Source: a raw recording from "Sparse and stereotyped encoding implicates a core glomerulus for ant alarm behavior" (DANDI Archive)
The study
The authors image the antennal lobe, the brain's first smell centre, in living clonal raider ants (Ooceraea biroi) given alarm pheromones, general odorants or paraffin oil (negative control). They ask how alarm pheromones are represented across its glomeruli and how alike this is between individuals.

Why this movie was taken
It is one of many recordings, from the unilateral alarm pheromone series; it was not chosen for what it shows. A worker 98-104 days into adulthood received 0.75% 4-methyl-3-heptanone, an alarm pheromone, from 2.3 to 7.3 s. Olfactory sensory neurons express GCaMP6s (ObirOrco-QF2, 15xQUAS-GCaMP6s), which brightens when calcium rises; their axons are imaged by two-photon microscopy in the right antennal lobe. Up is lateral, right is anterior, though the picture may be rotated or mirrored. Left: fluorescence, dim planes brightened. Right: rise over the first two volumes, black (0% or less) to white (+150%); falls are not shown, and movement or depth drift can cause speckle, patches or bright edges. Both are maximum projections of 8 of 33 planes (35-140 µm deep, 15 µm apart), so depth is lost. Sideways shifts were corrected; bleaching was not. 40 frames, about 1.2 s apart, 0-47.18 s; 0.385 µm per pixel.

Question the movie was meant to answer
Does fluorescence in the antennal lobe change around the odour, and if so where, when and for how long?

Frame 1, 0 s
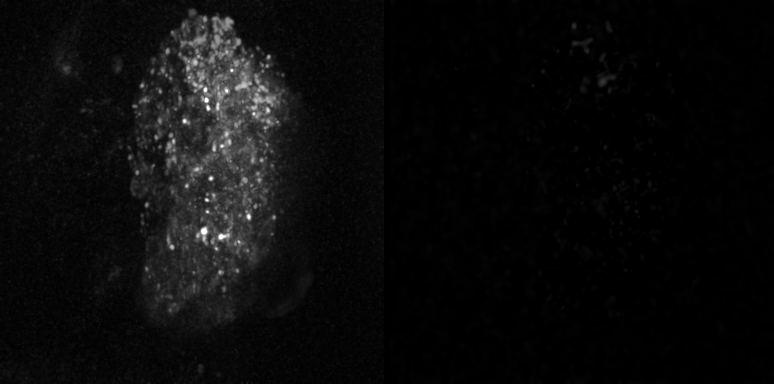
The olfactory sensory neurons of this ant are at rest, about two seconds before the alarm pheromone arrives. Their cell bodies lie in the antenna, where odorant receptors pair with Orco to form odour-gated channels. Their axons run to the antennal lobe, where, from other work on insects, neurons sharing a receptor generally converge on the same glomerulus and synapse with projection neurons and local interneurons. The clonal raider ant has roughly 500 glomeruli, far more than a fly. When an odorant opens the channels, spikes reach the terminals and calcium enters there, so GCaMP6s reports sensory input to the lobe rather than its output.

GCaMP6s fills an elongated lobe, with grainy axonal neuropil and many bright puncta, densest toward the presumed lateral end. The puncta could be calcium-rich boutons, but some are probably indicator accumulations in this old worker; resting brightness alone cannot tell calcium from expression. The rise map is nearly empty, as it must be when this volume is part of its own baseline, so its faint specks understate the true noise and motion. The test is whether 4-methyl-3-heptanone drives a few glomeruli or many, and how long their calcium stays raised.

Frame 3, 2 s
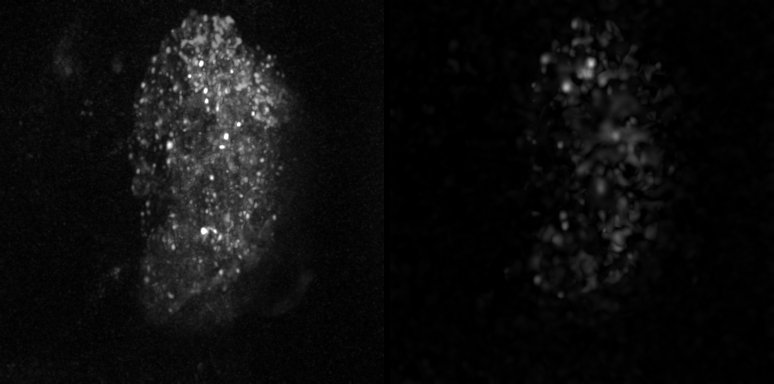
The lobe has probably moved slightly in depth just as the alarm pheromone valve opens, so a sensory response cannot yet be separated from movement. At 1 s the terminals were still near rest. In this volume, the first outside the baseline, rises appear along almost the whole lobe, as small spots and fragments with a few brighter patches toward the presumed lateral end and a more diffuse one in the middle.

Receptor-driven calcium entry should brighten whole glomeruli. Here, some puncta brighten while others fade, including one of the bright pair toward the opposite end, and a faint spot outside the lobe blurs too, as expected if different tissue slid into the planes. The diffuse central patch could be early calcium entry, but odour also needs time to reach the antenna. A similar widespread step comes at this moment in two other recordings of the same ant, one of them with a different alarm pheromone, so it is unlikely to be specific to this odour. A response should persist and resolve into compact glomeruli.

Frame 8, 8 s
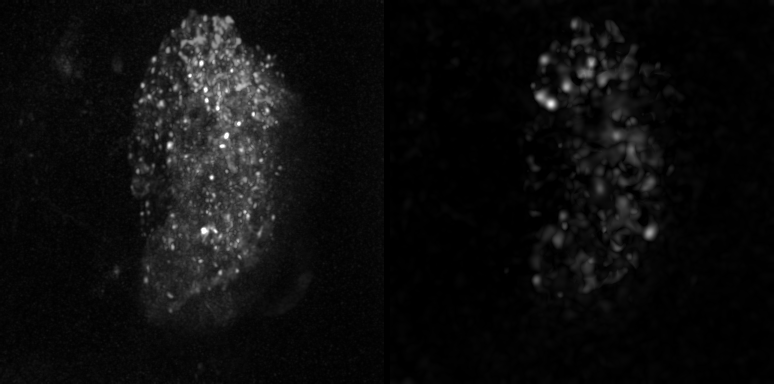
A few olfactory sensory neuron terminals are now most likely responding to 4-methyl-3-heptanone. A compact, touching pair of spots on the lobe's edge near the presumed lateral end is almost dark at 5 s, appears at 6 s, and in its brighter member reaches a rise of about 120% by 7-8 s, just after the valve closes. Another spot on the opposite edge, nearer the presumed medial end, climbs more slowly, from under 30% at 5 s to over 80% at 8 s. Receptor-driven spiking and calcium entry at one or a few glomeruli would fit, with the roughly 4 s lag probably including odour travel and slow GCaMP6s rise.

Movement is unlikely for these spots. Tissue outside the lobe shifts into view at 5-6 s but has largely gone when they are strongest, and in a second recording of this ant with the same odour the same sites brighten with a similar delay, whereas 4-methyl-3-hexanol mainly brightens others. The older lateral patches and the diffuse central one persist without steady growth and the wider speckle dims together at 5 s, so they look more like displaced tissue than early odour input. Most of the lobe shows no clear response.

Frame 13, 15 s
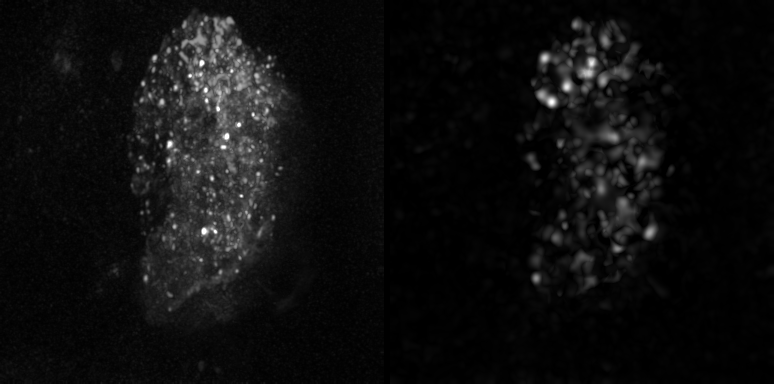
The responding terminals still hold raised calcium more than seven seconds after the valve closed. The touching pair on the edge near the presumed lateral end peaks at 10-12 s and has dimmed only slightly by 15 s; the spot on the opposite edge, nearer the presumed medial end, holds until 13 s and then loses about a sixth of its rise. GCaMP6s usually decays within a few seconds, so the indicator alone would not explain this plateau. Continued spiking is more likely, perhaps because 4-methyl-3-heptanone lingers around the antenna or its receptors stay active. In moths, pheromone neurons can keep firing long after a stimulus ends, either from odour released by the delivery tubing or from the antenna itself (PMC11449909).

The wider gain at 15 s is probably not recruitment of new glomeruli. Lateral patches, central patches and fine speckle strengthen together, some puncta swap brightness, and a faint curved structure outside the lobe's medial end fades, all pointing to another depth shift. The responding sites do not join that gain but dim slightly through it, which separates odour-driven input from motion.

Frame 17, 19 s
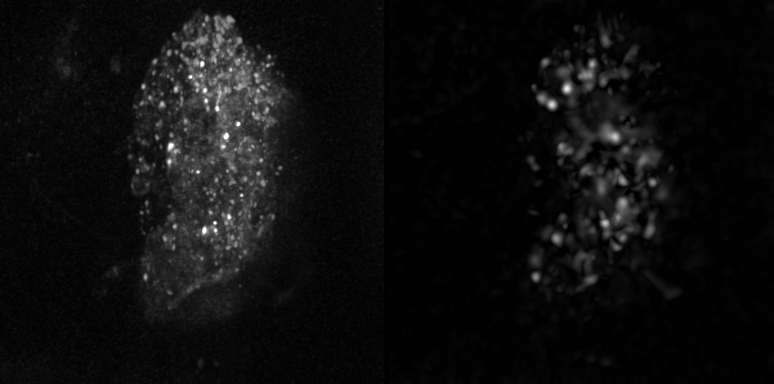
The responding terminals are slowly losing their raised calcium, although much remains more than ten seconds after the valve closed. From 15 to 19 s the inner spot of the touching pair loses about a fifth of its rise, its outer spot about a quarter, and the spot on the opposite edge about a third. A gradual fall at all three fits spikes that slow as 4-methyl-3-heptanone clears or its receptors close; a fixed depth offset would stay level.

Movement continues around them. At 19 s patches at the lateral tip weaken, the diffuse central patch spreads, new puncta appear toward the medial end, and the curved structure outside the lobe brightens, which should not follow odour input, so the brain has probably shifted in depth again. The opposite-edge spot stretches in that volume, so its step at 19 s may be partly motion, but it lies on the course it was already following. A separate pair of puncta just inside the edge midway along the lobe also brightens from 13 to 18 s, while most of the lobe changes little; local spontaneous firing is possible, though the recent depth shifts could also expose it.

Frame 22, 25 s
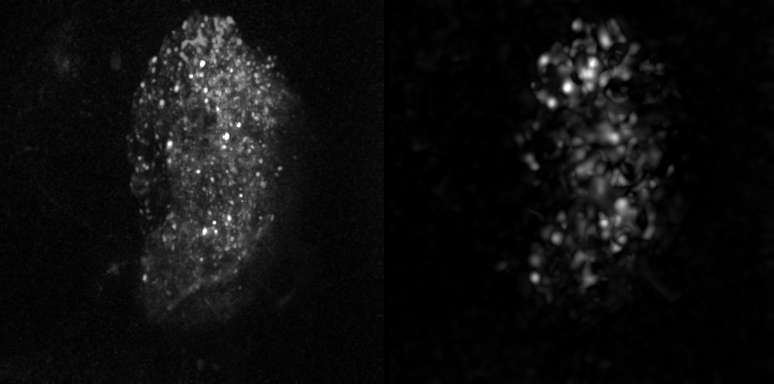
The responding terminals keep losing calcium only slowly, about 18 s after the valve closed. The inner member of the touching pair holds a rise of about 100% from 19 to 25 s, while the outer member declines gently to about half and is faint by 25 s. The opposite-edge spot drifts down in step with the outer one, also to about half. Such slow falls, much slower than GCaMP6s itself, fit firing that wanes as 4-methyl-3-heptanone clears or its receptors close.

The neighbouring lateral patches behave quite differently, dimming at 22 s and then strengthening together by 25 s. Fresh receptor input this late is unlikely: the resting pattern at the lateral tip rearranges in the same volumes, and fragments also appear along the lobe's edge, so a new depth shift fits better. The pair and the opposite-edge spot barely follow that swing, so displaced tissue does not easily explain their course. The diffuse central patch shows no decline after the odour, which favours a lasting offset there.

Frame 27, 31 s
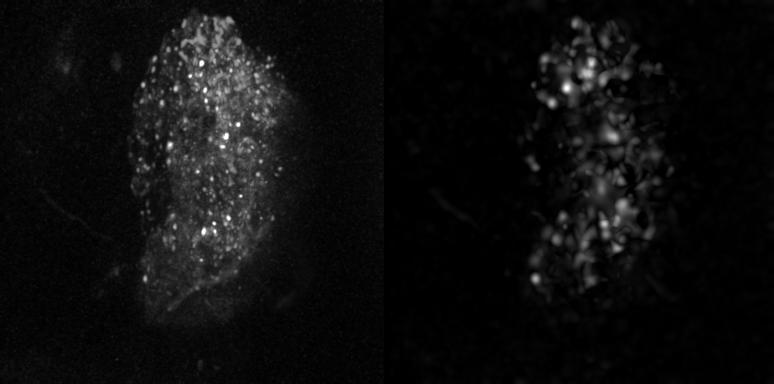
The olfactory sensory neurons show no convincing new response to the alarm pheromone 20 to 24 s after the valve closed. Patches at the presumed lateral end dim together at 27 s, recover at 28-29 s, then weaken unevenly. Separate glomeruli with no new odour pulse are unlikely to fall and rebound in such close step, so small brain movements, perhaps from muscle contraction or haemolymph pumping, are a better guess.

A thin process outside the lobe, possibly a trachea or nerve fibre and only faint before, becomes distinct at about 29-31 s, supporting a change in depth. The responding sites mostly keep to their slow decline. The pair's outer spot flickers up at 28-29 s but is lower by 30-31 s than at 25 s, the inner one falls from about 100% to below 90%, and the opposite-edge spot stays just above 40%. Calcium is therefore probably still raised, and falling, in these few terminals. Persistent central patches could be lingering calcium, but their steadiness favours a lasting tissue offset.

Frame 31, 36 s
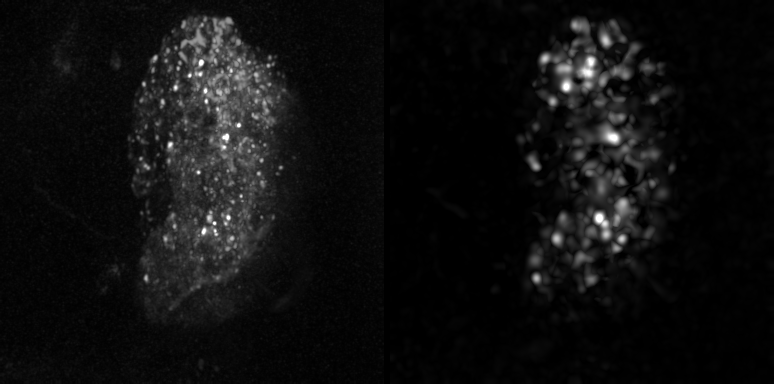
The lobe-wide dip and rebound late in this interval is most likely another brief brain movement rather than renewed sensory input, nearly half a minute after the valve closed. Rises change little overall from 31 to 34 s, then patches near the presumed lateral end and the bright central one dim together at 35 s and exceed their earlier level at 36 s. Puncta toward the medial end also strengthen at 36 s; one of them starts to brighten at 35 s, while the rest dip, and becomes very bright at 36 s as its resting neighbours rearrange.

The thin process outside the lobe nearly disappears at 35 s and partly returns at 36 s. It should not follow odour input, so its matching course supports a depth shift. A synchronous burst of spontaneous firing cannot be excluded, but would not easily explain this. The touching pair and the opposite-edge spot hardly join the swing: they end the interval at or slightly below where they began, still well above rest in the pair's inner member. That fits a waning odour response, while other spots along the lobe's edge that flicker with the lobe do not.

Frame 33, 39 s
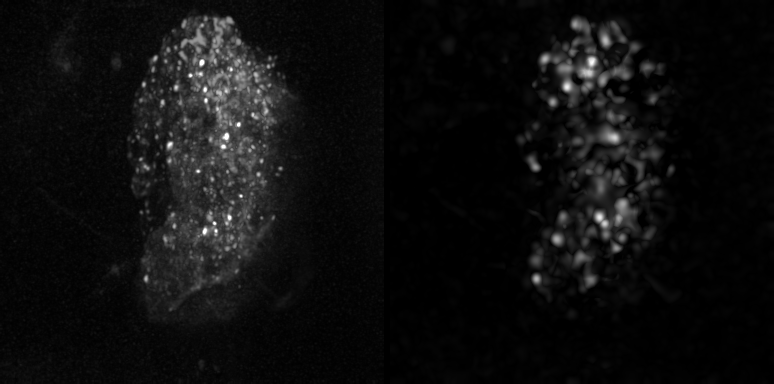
The sensory terminals lose the brief gain of 36 s without settling back to their starting state, which fits the brain relaxing after a small movement better than the end of an odour response. The central patch drops first, by 38 s, and the very bright medial punctum fades more gradually, while the lateral patches hold until 38 s and weaken by 39 s. GCaMP6s could also fade over two to three seconds after a short burst of spontaneous firing, so speed alone does not decide it.

Tissue outside the lobe favours movement: the thin process grows fainter, a short new fragment appears beside the lobe, and a curved structure beyond the lateral end becomes clearer. A compact elongated spot midway along the lobe's edge barely changes. Lingering calcium is possible there, but more than 30 s after the valve closed such steadiness more probably reflects a lasting depth offset. No site shows new odour-driven input.

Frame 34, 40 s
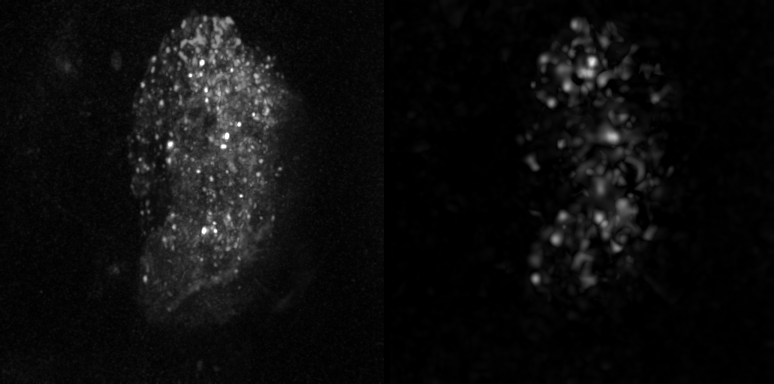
The olfactory sensory terminals show no new odour response, and the fading that began after 36 s continues, more than half a minute after the valve closed. Between 39 and 40 s, lateral patches, medial puncta and the elongated spot on the lobe's edge all weaken, while the central patch dims only slightly and a few small spots appear or sharpen. Slowing spikes could let calcium fall at many terminals, but so many sites fading within about a second, as others emerge, more probably means that tissue is sliding through the planes.

The resting image agrees: the curved structure beyond the lateral end shrinks to a blur, one punctum along the lobe's edge brightens and others fade. The edge spot, which I called nearly steady, now dims with the rest, so it gives little support for lingering odour-driven calcium.

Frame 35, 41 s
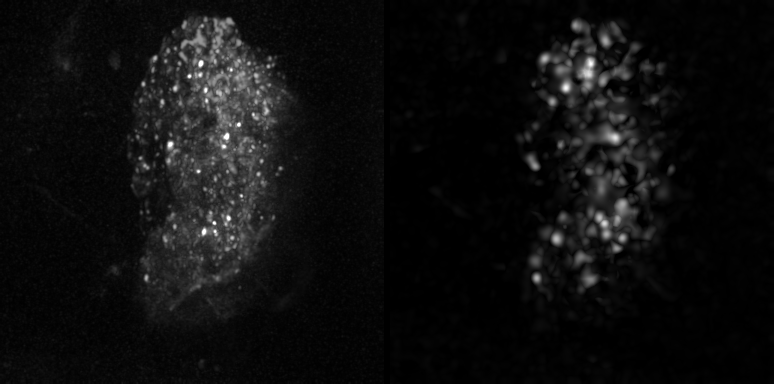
The sensory terminals regain brightness across most of the lobe within about a second, more probably because the brain has moved back in depth than because olfactory receptors are driving them again, over half a minute after the valve closed. Lateral patches strengthen, the central patch spreads sideways, the elongated spot on the lobe's edge recovers, and several puncta toward the medial end brighten or appear. One spot on the opposite edge, nearer the lateral end, weakens instead.

Tissue outside the lobe changes too: the curved structure beyond the lateral end returns, a faint thin process appears beside the lobe and shows in the rise map, and the dim medial neuropil fades. These structures should not follow odour input. A synchronous spontaneous burst could raise calcium this fast, but would not explain them. The fading I described at 40 s was therefore only a brief dip, not a recovery toward rest.

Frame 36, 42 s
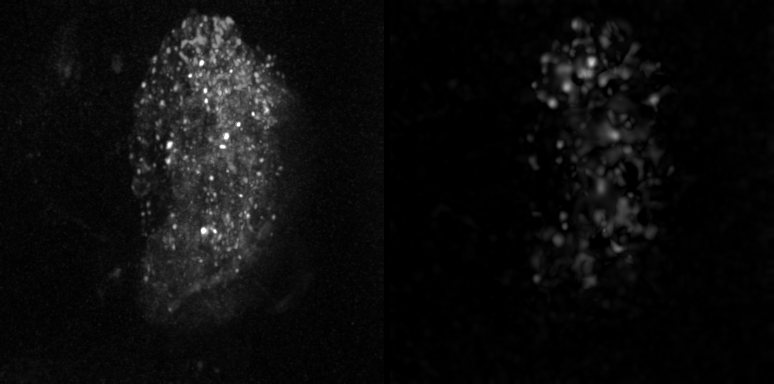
The sensory terminals lose the brief gain of 41 s within a single volume, so the brain has most probably slid back in depth, rather than odour input ending 35 s after the valve closed. The lateral patches dim, the elongated spot on the lobe's edge nearly fades, and a cluster of medial puncta drops sharply. The central patch falls too, by more than a third, so it moves with the rest and is mainly displaced tissue. GCaMP6s usually takes a second or more to decay, so losing most of a signal this fast is hard to explain by calcium clearance alone.

The touching pair near the lateral end and the odour-linked spot on the opposite edge hardly change, which sets their remaining calcium apart from the motion. Another spot on the opposite edge, nearer the lateral end, does the reverse of the lobe: it weakened at 41 s and now brightens. The thin process beside the lobe also fades from the rise map while a curved structure beyond the medial end sharpens. Muscle contraction or haemolymph pumping could move the brain to and fro, but the movie does not report the cause, and sampling every 1.2 s cannot give its true rate.

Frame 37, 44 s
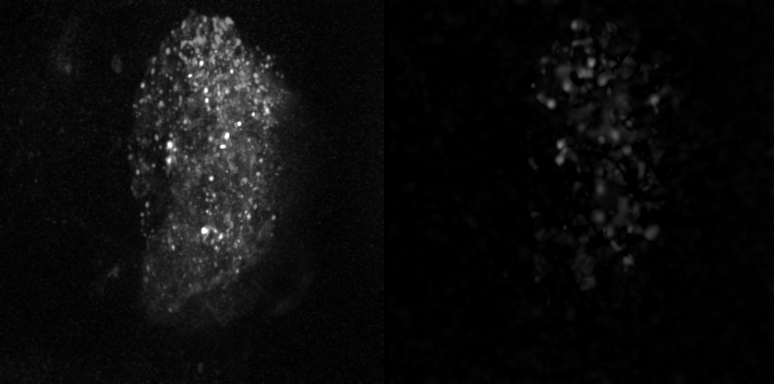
The sensory terminals lose much of their remaining apparent calcium rise, probably because the brain has moved closer to its starting depth rather than because odour input has only now ended, more than 36 s after the valve closed. Lateral patches dim together, small medial puncta nearly vanish from the rise map, and the diffuse central patch shrinks to a weaker core. The second of the bright resting pair near the medial end, which had faded as the lobe shifted, is bright again. Spontaneous firing could have slowed at many terminals, and bleaching may lower everything gradually, but neither would bring that punctum back.

One site does the opposite. Just inside the lobe's edge, about 10 µm from the elongated spot, which stays faint, a two-lobed group of terminals brightens on puncta that were already visible at rest. Its lower lobe has climbed in the resting image at nearly every volume since 38 s, through both swings of the lobe, so local calcium entry is plausible there. Thin lines also come into view at the medial end and the curved structure beyond it broadens, as expected if different tissue enters the planes. The touching pair near the lateral end is still moderately raised, so some odour-driven calcium may remain.

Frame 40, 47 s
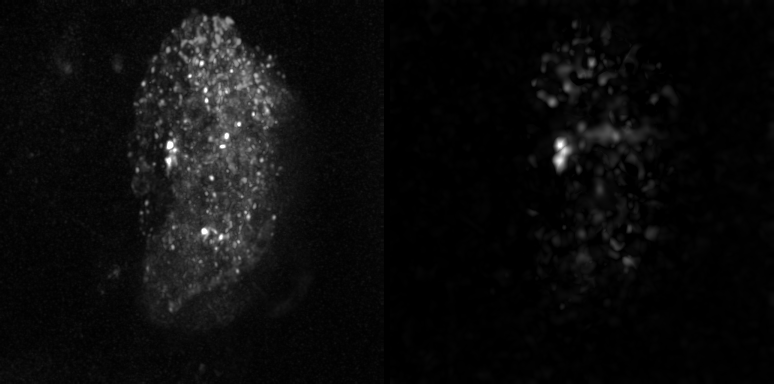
One small group of sensory terminals, just inside the lobe's edge, shows the strongest local rise of these last volumes, but its late timing argues against a direct response to the alarm pheromone, whose valve closed almost 40 s earlier. The two-lobed site strengthens at 45 s, again by 46 s, and reaches a rise of about 130% at 47 s. Lateral patches join it at 45 s but then weaken. A spontaneous burst in neurons sharing a glomerulus could raise calcium this way.

Movement is a weaker rival here. The surrounding anatomy now closely matches that of 5-7 s, when the same puncta were much dimmer, and they brighten in place, along with the neuropil around them. Only a very local shift could mimic that. The central patch becomes a straight band across the lobe, perhaps from motion during scanning.

Most of the lobe ends close to its starting state, as expected once the brain is back near its first depth. The touching pair and the opposite-edge spot keep roughly a quarter to two fifths of their peak rise, so the odour response that began at 6 s has faded over tens of seconds without quite ending.

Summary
Olfactory sensory neurons carry odour signals from the antenna to the antennal lobe, where neurons sharing a receptor generally converge on one glomerulus (known from other insects). GCaMP6s reports calcium in these axons, so it shows sensory input. At 0 s the terminals rest, with many bright puncta. Rises appear along the lobe at 2 s, too early and too irregular to credit to 4-methyl-3-heptanone; other recordings of this ant show a similar step. From 6 s a touching pair of spots near the presumed lateral end and a spot on the opposite edge brighten, peak at about 90-140% by 10-13 s, and then fade slowly to the end of the recording. A second recording of this ant with the same odour shows the same sites, delay and slow fading. Elsewhere the lobe brightens and dims in step with structures outside it, as at 36 and 41 s, which mostly indicates depth movement. By 47 s most rises have faded and the resting pattern again resembles the early volumes, so the brain has probably returned near its starting depth. A separate two-lobed site just inside the edge brightens from about 39 s and strongly at 45-47 s.

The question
Yes, but at few places. Fluorescence rises with the odour at two small sites, the touching pair and the opposite-edge spot, probably one or a few glomeruli. It starts 3-4 s after the valve opens, peaks a few seconds after it closes, and halves about 10 s later at the opposite-edge spot but only after some 25-30 s in the pair's brighter member. These sites largely ignore the lobe's movements. Firing that outlasts the pulse is likely, from lingering odour or from the receptors themselves; moth pheromone neurons can do the same (PMC11449909). The wide pattern at 15, 36 and 41 s is mainly displaced tissue, since it largely disappears as the starting anatomy returns. The two-lobed rise at 47 s is too late for a direct response. No lobe-wide odour activation is visible.

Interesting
1. The two-lobed site is very bright at 47 s, when the rest of the lobe is near baseline and its anatomy matches volumes in which the site was dim. It also brightened at 13-18 s. Spontaneous firing in one receptor class is therefore plausible. Confidence is moderate. Single-plane traces and long odour-free recordings would test it.

2. The brain appears to shift near odour onset and return about 40 s later. Alarm pheromone might trigger muscle contraction or faster haemolymph pumping, or the start of recording or the air valve may be responsible, since the onset step recurs in this ant with another odour. Confidence is high for movement, low for its cause. Repeated trials with paraffin oil, body-movement tracking and a calcium-insensitive marker would separate these.

3. Resting puncta differ greatly in brightness. Of a bright medial pair, one stays bright throughout, while the other fades to about a third and returns with the brain, so it mainly reports depth. The steady ones could be indicator accumulations in an old worker, or calcium-rich boutons. Confidence is low. Comparing young and old workers, and removing calcium, would help decide.

